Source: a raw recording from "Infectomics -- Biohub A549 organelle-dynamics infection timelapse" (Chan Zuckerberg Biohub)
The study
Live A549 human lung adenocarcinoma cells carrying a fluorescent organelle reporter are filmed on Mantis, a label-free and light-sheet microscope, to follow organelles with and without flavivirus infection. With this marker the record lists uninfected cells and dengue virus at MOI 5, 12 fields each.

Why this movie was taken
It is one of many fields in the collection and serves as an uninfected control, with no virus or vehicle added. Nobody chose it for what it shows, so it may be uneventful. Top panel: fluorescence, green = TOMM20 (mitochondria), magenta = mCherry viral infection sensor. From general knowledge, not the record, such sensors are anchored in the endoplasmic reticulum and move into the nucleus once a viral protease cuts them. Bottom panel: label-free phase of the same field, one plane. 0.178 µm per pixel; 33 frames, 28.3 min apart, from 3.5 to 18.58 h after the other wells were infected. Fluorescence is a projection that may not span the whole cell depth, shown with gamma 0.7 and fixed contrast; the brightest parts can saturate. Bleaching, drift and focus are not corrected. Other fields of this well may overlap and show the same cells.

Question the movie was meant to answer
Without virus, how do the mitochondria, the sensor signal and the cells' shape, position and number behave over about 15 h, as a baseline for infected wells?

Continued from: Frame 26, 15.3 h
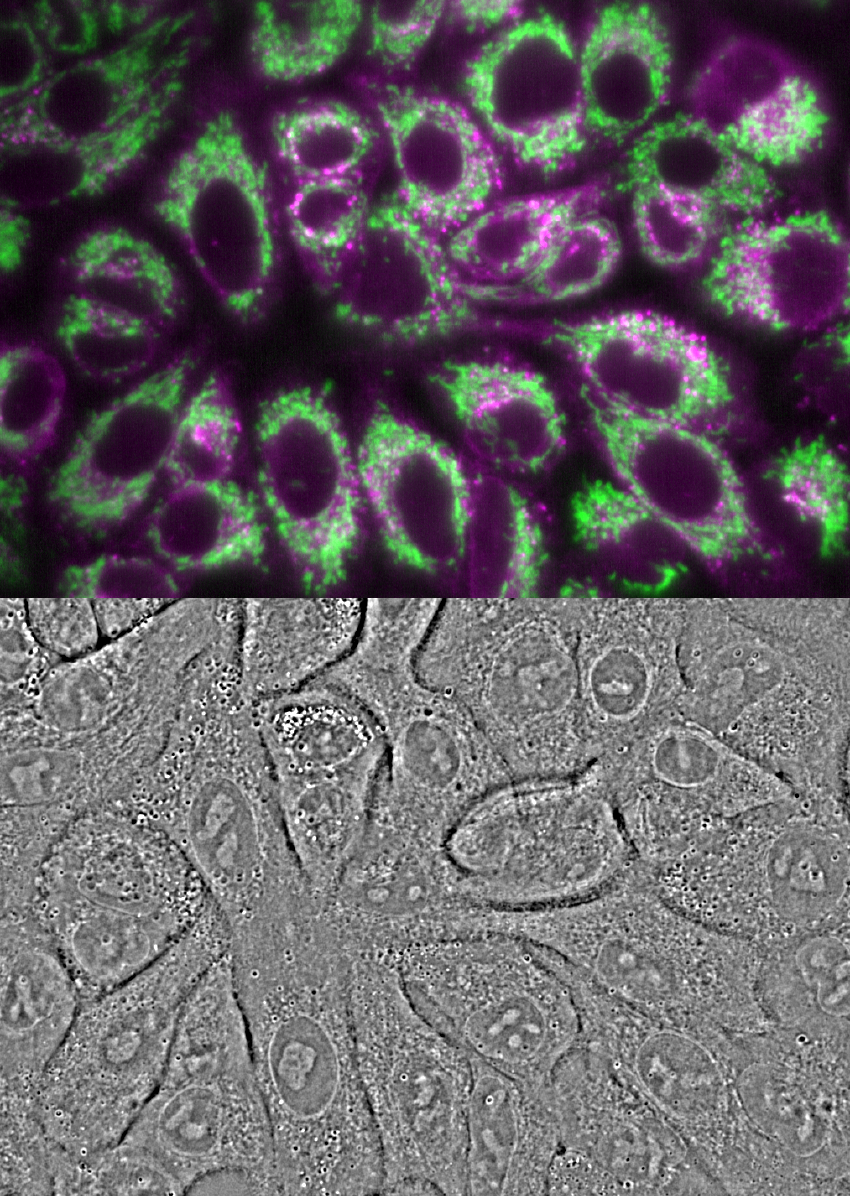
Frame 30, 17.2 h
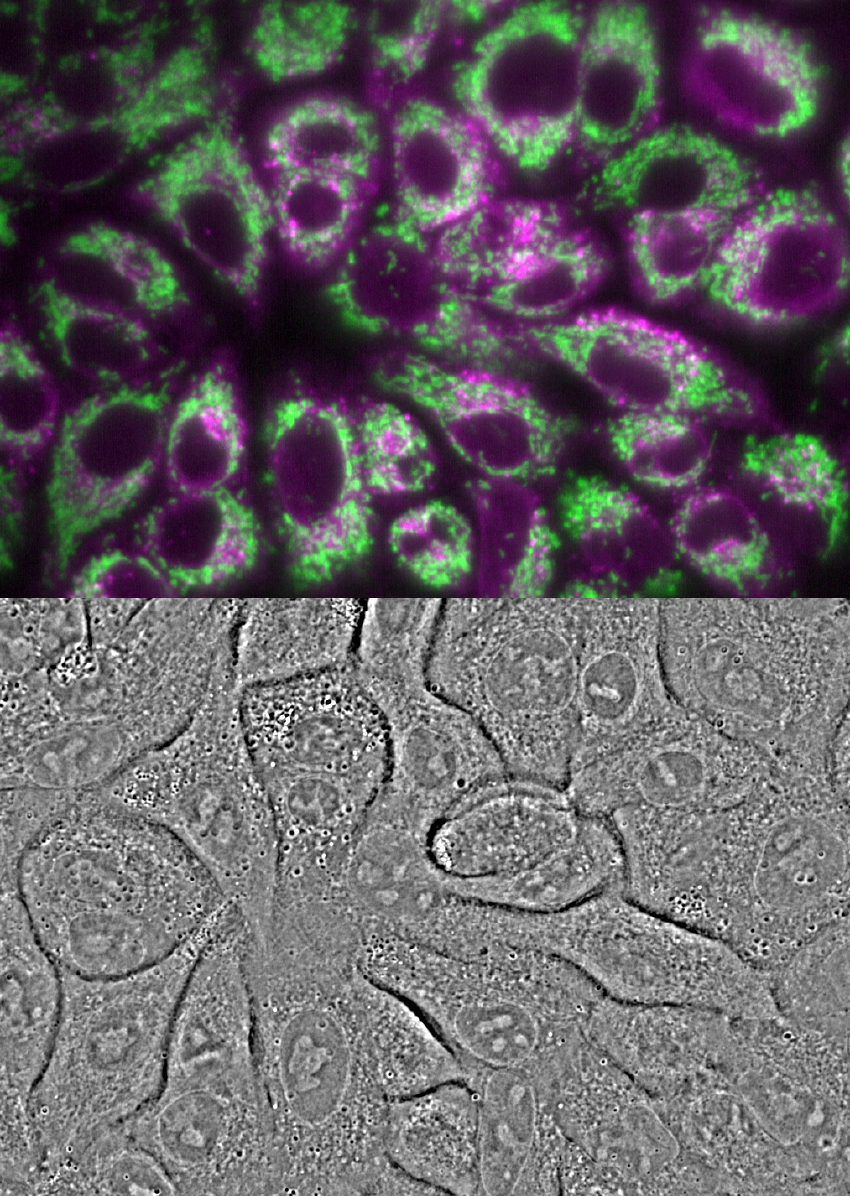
The sheet completes two more divisions near the bottom, almost in step. The lower-central cell loses its clear nucleus and contracts by 15.8 h, while its right-hand counterpart is still flat and nucleated. Both are spheres by 16.2 h and paired daughters by 16.7 h, so the later starter goes from interphase to division in under an hour. At 16.2 h, TOMM20 grains surround a mitochondria-free zone in each, probably chromosomes and spindle.

The right-hand daughters re-spread faster: by 17.2 h they are nearly flush with the sheet, nuclei facing each other and mitochondria mostly away from the sister. The other daughters keep sharp phase borders and patchier mitochondria.

The undivided cell of the compact pair may be entering mitosis next: its nucleus is clear at 16.7 h, but by 17.2 h mitochondria and puncta cover that area. Nuclear tilt or overlap by its neighbour could also explain this. At the upper right, an interphase cell's mitochondria re-spread from one flank around much of its nucleus.

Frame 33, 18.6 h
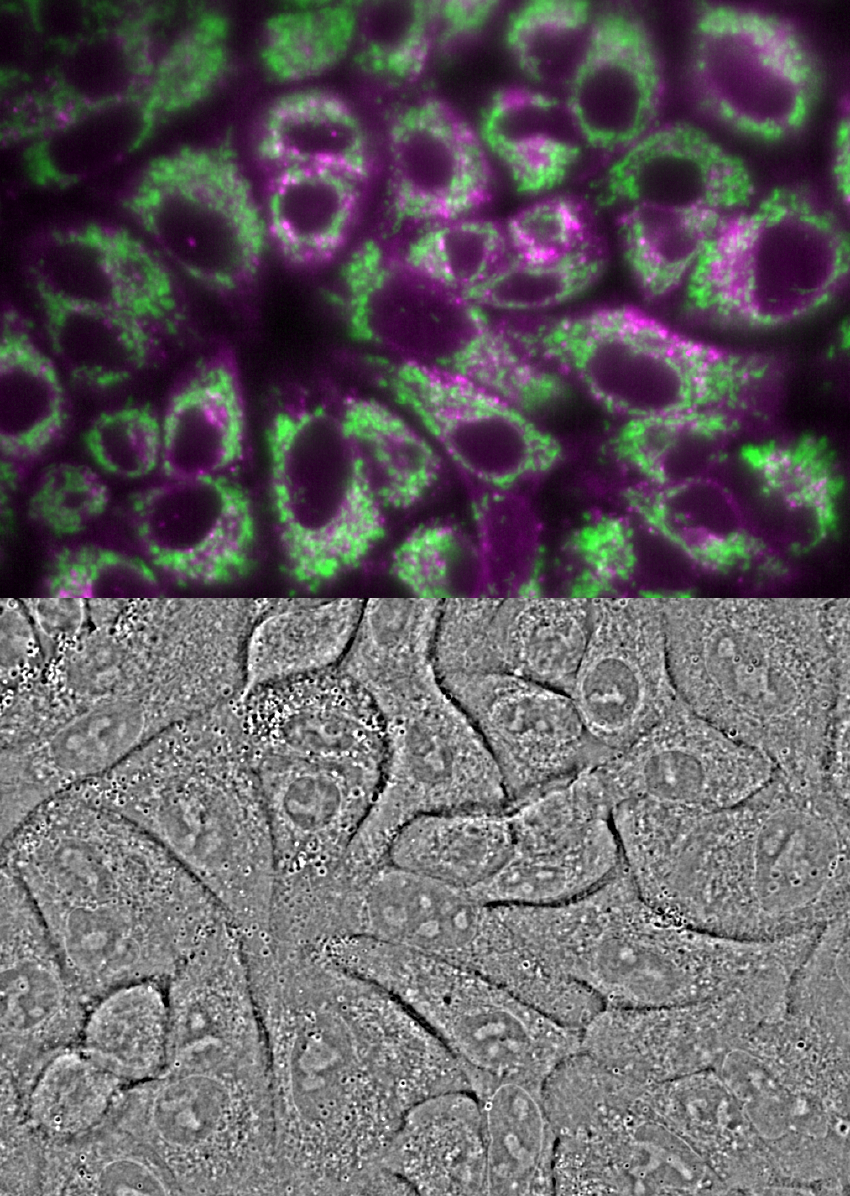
The sheet ends the movie still proliferating, with three more divisions. The remaining original cell of the compact pair rounds by 17.6 h and has two daughters by 18.1 h, so its veiled nucleus at 17.2 h did mark mitotic entry. Both daughters stay against the cell that nestled there after the pair's earlier division, with TOMM20 and sensor puncta around re-formed nuclei.

The large upper-right cell goes from flat and nucleated at 17.2 h to organelle-filled and contracted at 17.6 h, then two daughters at 18.1 h. By 18.6 h these have nucleoli and mitochondria mostly opposite the sister. The lower-left cell that had earlier squeezed past its neighbours is still only contracting at 17.6 h, yet is two spheres by 18.1 h, so that deformation did not stop it from dividing. Its daughters' dim TOMM20 strengthens as they spread, probably because mitochondria settle back into the imaged depth.

Fourteen divisions have been seen in view and one more is probable at the bottom edge, with no clear death. Sensor puncta persist, and the nuclear signal stays diffuse and weak, without the strong accumulation expected from protease cleavage.

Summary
These uninfected A549 cells form a healthy, proliferating sheet that makes room for new cells by rearranging. Fourteen divisions are seen in view and one more is probable at the bottom edge: two by 4.4 h, four by 7.3 h, then others through 18.1 h. A dividing cell loses its nuclear outline, contracts and rounds while mitochondria and sensor puncta fill the former nuclear area. It then splits, with organelles going to both daughters. Rounding to division often takes under an hour, but one cell stayed round for at least 1.4 h (5.4-6.8 h), and mitochondria were already creeping over its nuclear area by 4.9 h. Most daughters rebuild nuclei and flatten within one to two hours, although those of the compact pair stay crowded against neighbours.

TOMM20 shows mitochondria mainly perinuclear in interphase, shifting between rings and one-sided masses. Spreading and migrating cells close the original gap within the field, from about 470 µm² at 3.5 h to 160 µm² at 10.1 h and none after 15.3 h. Between about 8.7 and 11.5 h, an elongated cell's nucleus narrows and then recovers as it slides past its neighbours; the same cell divides at 18.1 h. No clear death was seen.

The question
The movie answers this partly. At both 3.5 and 18.6 h, mitochondria form dense perinuclear networks, and sensor appears as cytoplasmic puncta with a weak diffuse nuclear signal. Mean sensor signal varies by only about a tenth with no lasting trend, and mean TOMM20 falls by about a tenth, mostly in a step near 12.5 h when background also drops, so this need not be biology or bleaching. No nucleus shows strong sensor accumulation. In a dengue-infected field of the same set, at the same contrast, most nuclei become several times brighter and some saturate by 18.6 h. Cells change shape mainly through mitosis, spreading and crowding (6.8, 11.5, 15.3 h), and their number rises through the divisions noted. Rounding, dim TOMM20 and one-sided mitochondria therefore occur without virus. Focus is uncorrected and cells cross the field edges, so growth rate remains unsettled, and one field cannot represent the well.

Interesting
1. Daughters often gather mitochondria opposite their sister (4.9, 8.2, 18.6 h), yet some form rings, and interphase cells shift them too. Transport on growing microtubule tips, reported in other human cells at the end of mitosis (PMC4538849), or centrosome position may set this layout. The pattern is clear; the cause here is a guess. Label microtubules and centrosomes, then perturb Miro, Cenp-F or dynein.

2. One central cell, apparently the first division's upper daughter, keeps diffuse sensor over its nucleus about one and a half times the typical level from 4.4 to 11.5 h, then falls to near typical by 13.4 h. Undivided compact-pair neighbours are similarly bright, so division need not be the cause. It may express more sensor, be thicker, or leak soluble mCherry. This could mimic weak early infection, though it stays far below late infected nuclei. I am sure of the signal, fairly sure of the cell's identity. Test with three-dimensional nuclear-to-cytoplasmic ratios and a non-cleavable sensor.

3. The granule-rich cell divides unequally by 13.9 h, and the upper daughter still holds most refractile granules at 15.3 and 18.6 h. Chance partitioning or clustering before division could explain it, and the daughters may then differ in metabolism. The imbalance is clear, but it is a single case and the granules' identity is unknown. Stain for lipid and lysosomes, then score many sister pairs.

